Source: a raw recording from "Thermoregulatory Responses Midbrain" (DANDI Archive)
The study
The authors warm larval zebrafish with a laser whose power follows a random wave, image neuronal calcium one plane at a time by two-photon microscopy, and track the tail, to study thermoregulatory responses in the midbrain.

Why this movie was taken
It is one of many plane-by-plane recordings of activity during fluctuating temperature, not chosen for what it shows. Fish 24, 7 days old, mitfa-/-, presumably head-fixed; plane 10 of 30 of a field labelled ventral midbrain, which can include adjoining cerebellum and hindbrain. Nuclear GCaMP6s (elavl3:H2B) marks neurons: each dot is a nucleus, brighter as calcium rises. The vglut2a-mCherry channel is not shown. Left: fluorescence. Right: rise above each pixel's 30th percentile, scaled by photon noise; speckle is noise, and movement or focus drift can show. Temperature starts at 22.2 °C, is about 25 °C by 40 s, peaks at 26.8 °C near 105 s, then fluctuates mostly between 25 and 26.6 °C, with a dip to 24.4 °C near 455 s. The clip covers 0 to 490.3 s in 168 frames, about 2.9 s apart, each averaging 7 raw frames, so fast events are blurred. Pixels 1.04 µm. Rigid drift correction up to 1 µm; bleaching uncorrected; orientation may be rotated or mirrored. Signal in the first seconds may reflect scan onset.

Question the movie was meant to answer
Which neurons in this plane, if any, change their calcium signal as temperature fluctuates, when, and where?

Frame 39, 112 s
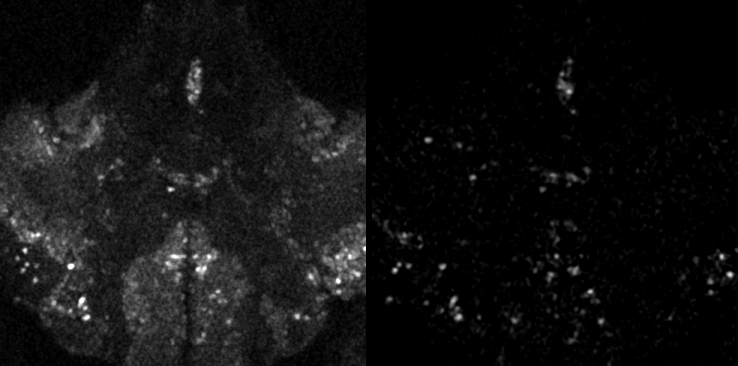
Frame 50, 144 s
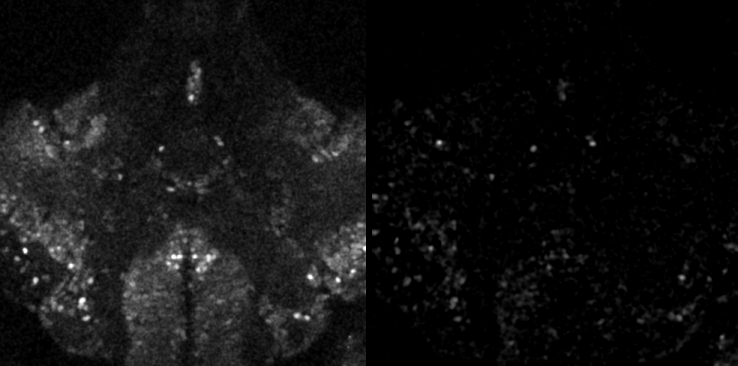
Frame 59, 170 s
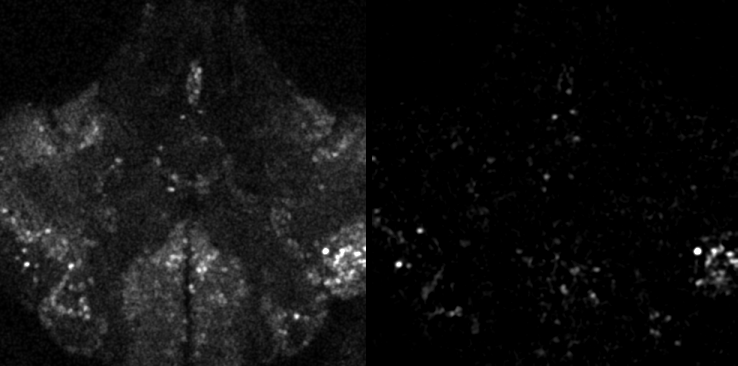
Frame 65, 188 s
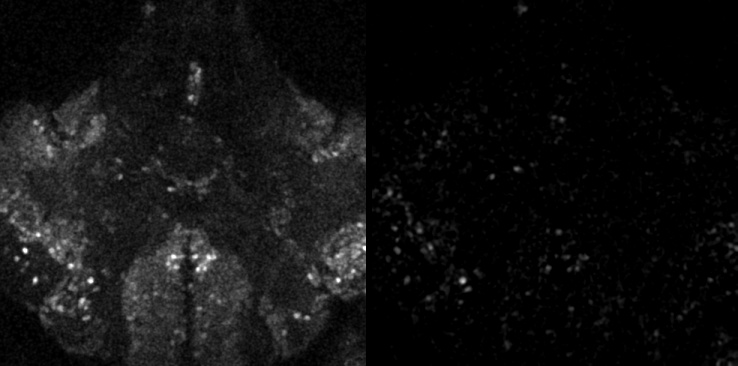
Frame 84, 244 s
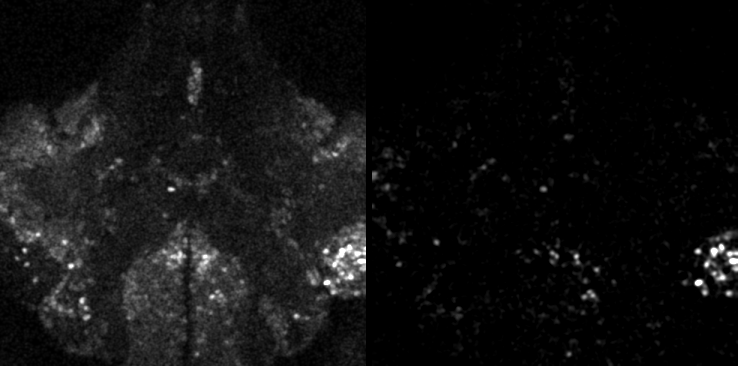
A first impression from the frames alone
A small bilateral set of medial neurons reports falling temperature rather than cold. Seen: these nuclei brighten with successive temperature falls (about 112, 138-144, 182, 226-238, 297, 326, 414, 440, 456 and 479 s) and dim on rewarming. At 449 s they sink partway while the fish is still at about 25.2 °C because cooling has paused. From the notes: nuclei picked at 130-300 s kept a median correlation of about -0.6 with rate of temperature change afterwards, with a lag of about 6 s. Known from other work: larval zebrafish hindbrain has ON, OFF and adapting thermal responses. Inference: these are rate-sensitive or strongly adapting OFF cells that carry direction of change, useful for deciding when to turn back toward warmth. Temperature falls and focus changes both recur, but some responses occurred while the midline arc kept its shape (402-420 s).

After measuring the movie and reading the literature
Neurons by the midline brighten during cooling
In one larval zebrafish, four neurons beside the brain's midline (one left, three right), with weaker companions on both sides, brighten about six seconds after the calculated temperature of the fish starts to fall, mostly following the direction and speed of change; the source paper already describes this class of response.

The missing tests come first. Focus could not be checked with the red channel, laser current was not supplied, and no experiment gives equal cooling steps from several temperatures. One added test was mixed: with sensor-kernel models tuned on the first half of the recording, a plain derivative beat temperature level in only 6 of 9 tip nuclei.

What is seen is solid. Nine of 42 nuclei at the tip of the medial territory, four left and five right, follow falling temperature in both halves of the recording, against 2.7% elsewhere. Four are strong, only one of them on the left. Their mean rises after 16 of 17 cooling episodes; the miss is the slowest. Seven nuclei picked on one stretch kept a median correlation of -0.71 with the rate of change in the next, 6 s later. Other fishes' temperature traces and shifted traces give nothing.

For the four strong cells together, change matters more than level. Fitted on the first half and tested on the second, rate explains 58% of the variance and level at most 20% at any lag, and rate wins in four of four cells. Cells chosen on the first half are brighter during cooling than when steady or warming at the same temperature in the second, though some bins hold two or three frames. Synthetic level cells never pass the rate criterion. A small level part remains. Fast adaptation and a true derivative cannot be told apart, and the sensor is slow. The fading during a cooling pause is real but happened once.

Focus movement is the main artefact. Annuli and two bright neighbours do not follow the stimulus, and the relation is strong whatever the shape of the midline arc. But one cell's centroid does shift with temperature, and whole-field components reduce the correlation to -0.61.

The response class repeats in five of five other movies, weakly in fish 10 and fish 8. The place does not: the closest plane has three cooling and seven warming cells there.

PMC10310322, the source paper, already reports a class driven by falling temperature, apart from a cold class. What may be new is only this local grouping in one fish. The temperature is calculated from laser current, so laser power or skin temperature may be what is sensed. Cell identity, mechanism and any use in turning back toward warmth are untested.

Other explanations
1. Focus or tissue movement from heating, about 7%. The decisive mCherry test cannot be run: channel not supplied. For: centroid of 268,204 shifts with dT (r -0.66), three companions show focus-like steps, and whole-field components weaken the partial r from -0.83 to -0.61 (10 components, which also carry neural signal). Against: partial r stays -0.83 after 10 arc components; -0.86, -0.89, -0.76 across arc-similarity terciles and -0.91 at 402-435 s; annuli and two neighbours do not follow.

2. Cold-level OFF cells, about 8% as sole explanation. For: zero-lag level r -0.62 in the second half and the mixed kernel-model comparison. Against: held-out R2 at most 0.20 at any lag, no maximum during the cooler first 100 s, no synthetic level cell passes.

3. Laser power or skin temperature instead of brain temperature: cannot be separated here; laser current is not supplied. It would change what is sensed, not the trace.

4. Swimming, <2%. Tail moves about 1% of the time; r -0.39 in 10 s bins.

5. Thermal quenching or light leak, <2%. Annuli do not follow, although the global mean does correlate at r 0.5 with falling temperature, possibly from many responding nuclei.

6. Chance from slow rhythms, <1%: surrogates and shifts.

Display and averaging: 2.9 s averaging, 5 s temperature samples and nuclear GCaMP6s blur time and can hide fast or sustained parts; shifting the trace by 2.5 s lowers r from -0.78 to about -0.6. The clipped, gamma-coded left panel flattens bright cells. A single plane cannot show depth. None of these would create a sign that follows cooling in a few nuclei but not their neighbours (inference).

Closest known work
PMC10310322 (opened) is nearest. Same: dataset, indicator, stimulus; a falling-temperature class distinct from a cold class. Left as possibly new: only the local grouping at this tip in one fish. Whether the cells are faster than cluster 4 was not tested; the paper itself warns that its 10 s window and slow indicator limit its time scales.
PMC12151342 (opened in passages): swim initiation depends on the temperature derivative; no map of cooling cells in the passages read.
PMC5985529 and PMC10849084 (attempted, not in the open collection): cited for rate-of-change neurons and for preoptic/habenula thermal navigation; unread, and could contain this.

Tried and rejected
Rejected as full explanations: drift, arc shape, annulus signal, tail movement, other fishes' stimuli, circular shifts, and level at any lag from -9 to 12 s.
Results against my reading: plain derivative better than level in only 6 of 9 tip nuclei and 4 of 8 rate-selected nuclei; free filter failed for the weaker trio 256,195, 266,176 and 241,199 (CV R2 -0.25 and 0.07); rectified model no clear gain (0.51 vs 0.48); location not replicated in fish 10; only 8/17 and 18/57 picks held in fish 10 and fish 8.
Dropped from my first draft: a claim that these cells are faster than the paper's cluster, never compared. In the plane, 45 nuclei are level-selected but only 17 hold out; not pursued. Search limit reached.

